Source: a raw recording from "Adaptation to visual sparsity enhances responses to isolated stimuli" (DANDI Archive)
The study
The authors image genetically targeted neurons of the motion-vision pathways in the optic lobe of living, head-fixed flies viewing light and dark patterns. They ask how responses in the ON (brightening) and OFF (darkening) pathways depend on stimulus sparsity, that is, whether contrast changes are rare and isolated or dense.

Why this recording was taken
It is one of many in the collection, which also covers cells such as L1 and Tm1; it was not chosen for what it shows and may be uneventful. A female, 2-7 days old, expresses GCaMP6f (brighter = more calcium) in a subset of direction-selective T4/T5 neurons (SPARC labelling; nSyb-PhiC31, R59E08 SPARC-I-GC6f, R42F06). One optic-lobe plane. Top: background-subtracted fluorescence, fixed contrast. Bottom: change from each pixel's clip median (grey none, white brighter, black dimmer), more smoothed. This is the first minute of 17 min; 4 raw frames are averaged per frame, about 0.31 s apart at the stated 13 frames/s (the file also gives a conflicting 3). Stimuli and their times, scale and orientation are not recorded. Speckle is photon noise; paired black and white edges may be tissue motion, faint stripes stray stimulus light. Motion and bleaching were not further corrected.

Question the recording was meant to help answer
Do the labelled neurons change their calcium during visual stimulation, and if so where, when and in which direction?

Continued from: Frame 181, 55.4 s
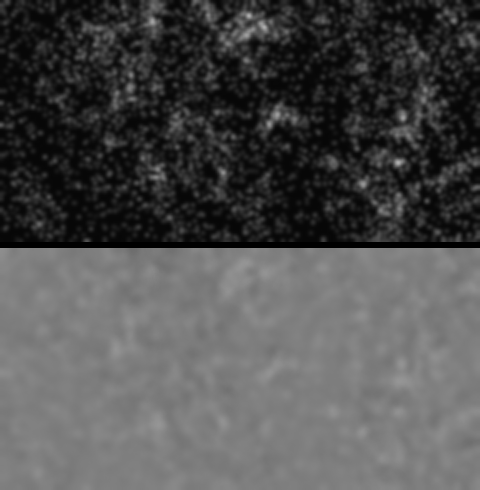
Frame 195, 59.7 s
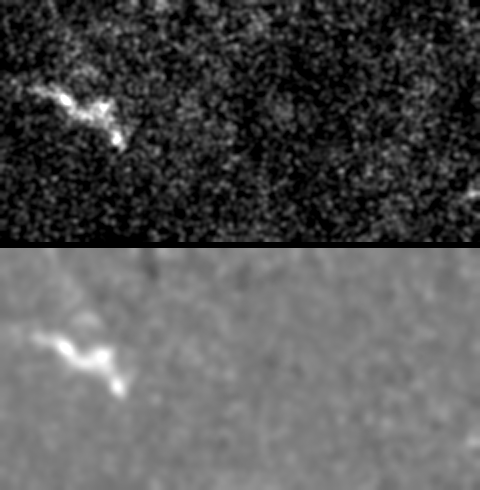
A labelled T4/T5 arbor ends the lull with a strong calcium rise. It is near rest at 59.1 s, faint along its length at 59.4 s and intense by 59.7 s, with three swellings standing out. It is the beaded process that fired at 6.2-7.1 and 10.8-11.1 s. The joint onset suggests one connected arbor, or tightly overlapping cells, depolarised strongly enough to open calcium channels throughout; the swellings could be varicosities or branch points.

Faint signal lay along nearly the same path at 56.0 and 57.5 s, as it did before the strong response at 10.8 s. The background has been brightening since about 56 s. The process therefore responds in the first and third brightenings but not clearly in the second, at 32-37 s. An ON-driven cell tuned to one direction of motion could do this if the direction differed, but the direction is unknown.

A separate patch was modestly raised at 56.9-57.8 s. Small paired marks then indicate tissue movement, so these weak changes are uncertain. At 59.7 s the central clumps are more diffuse and other resting clumps slightly darker, which could be a depth shift rather than inhibition; such a shift does not readily explain the arbor's rise. A small spot at the far plane edge brightens too. Whether calcium has peaked is unknown.

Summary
T4/T5 neurons compute local motion direction by combining delayed and undelayed excitatory and inhibitory inputs. Preferred motion depolarises them and opens calcium channels, which GCaMP6f reports. T4 responds to moving brightening and T5 to moving darkening (PMC5582866). That mechanism comes from other work; this movie shows its calcium output, without recorded stimulus times.

The background does carry a stimulus trace. Its photon noise rose at about 7-12 s, fell at 21.5-26.5 s, rose at 32-37 s, fell at 45.5-51 s and rose again from 56 s, while resting neurites did not brighten with it. It is probably stray light from the display. In L1 and Tm1 recordings of the same dataset such noise flickers with a 2 s period, and L1 calcium moves opposite to it, as expected if it follows display light.

The sparsely labelled neurites rested at dim, steady calcium whenever this light was steady and responded in local bouts around its changes. In the first brightening a beaded process (6.2-7.1 and 10.8-11.1 s), a bent neurite and hook (11.4-12.3 s) and an edge neurite (8.0 and 13.2 s) fired. In the first darkening a lobed arbor (23.7 s), another edge process (24.3-25.2 s) and a branched group (25.5 s) responded. The second brightening drew in the central clumps (33.5 s) and a third arbor (34.8 s); the second darkening a bright pair (47.1 s), a ring-shaped arbor (47.1-50.2 s) and a hooked process (48.6-50.5 s). The beaded process rose again at 59.7 s. Most rises were fast and cleared within about a second, fitting brief drive followed by calcium extrusion and buffering. Tissue movement produced the paired marks around 37 s and 47 s.

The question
Largely answered, with an inferred stimulus. The labelled neurons change their calcium, and the changes cluster where the background light changes: 47 of 56 active samples fell in the 42% of the minute when it was between its steady levels, and most others came within about 2 s of a change. This is correlation over five changes, without a darkness control, so spontaneous activity is unlikely but not excluded. All clear changes are increases, confined to particular neurites. No convincing decrease occurred; dark marks are best read as movement, and dim resting signal could hide inhibition. Preferred direction, T4 versus T5 identity of each cell and any effect of sparsity remain undetermined.

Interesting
1. Sites differ in the light change they follow. The beaded process, central clumps and third arbor responded mainly to brightening; the lobed arbor, branched beads, bright pair, ring and hooked process mainly to darkening; two edge neurites to both. A mixture of T4 and T5 would do this. Moderate confidence, with few repeats. Test: align all 17 minutes to stimulus records.

2. The beaded process fired in the first and third brightenings but not clearly in the second, when activity instead stepped from the edge neurite through the centre to the third arbor. Bright edges moving in different directions would explain it. Low confidence. Test: present edges in known directions and map receptive fields.

3. In the branched group, the beads rose over half a second after the edge neurite (24.6-25.2 s), and stayed near rest when that neurite fired in both brightenings, but all parts cleared together. This could mean overlapping cells of different polarity, or compartmental calcium entry in one. Moderate confidence in the lag, low in its cause; absolute times depend on the disputed frame rate. Test: trace single cells in volume and image voltage and calcium together.

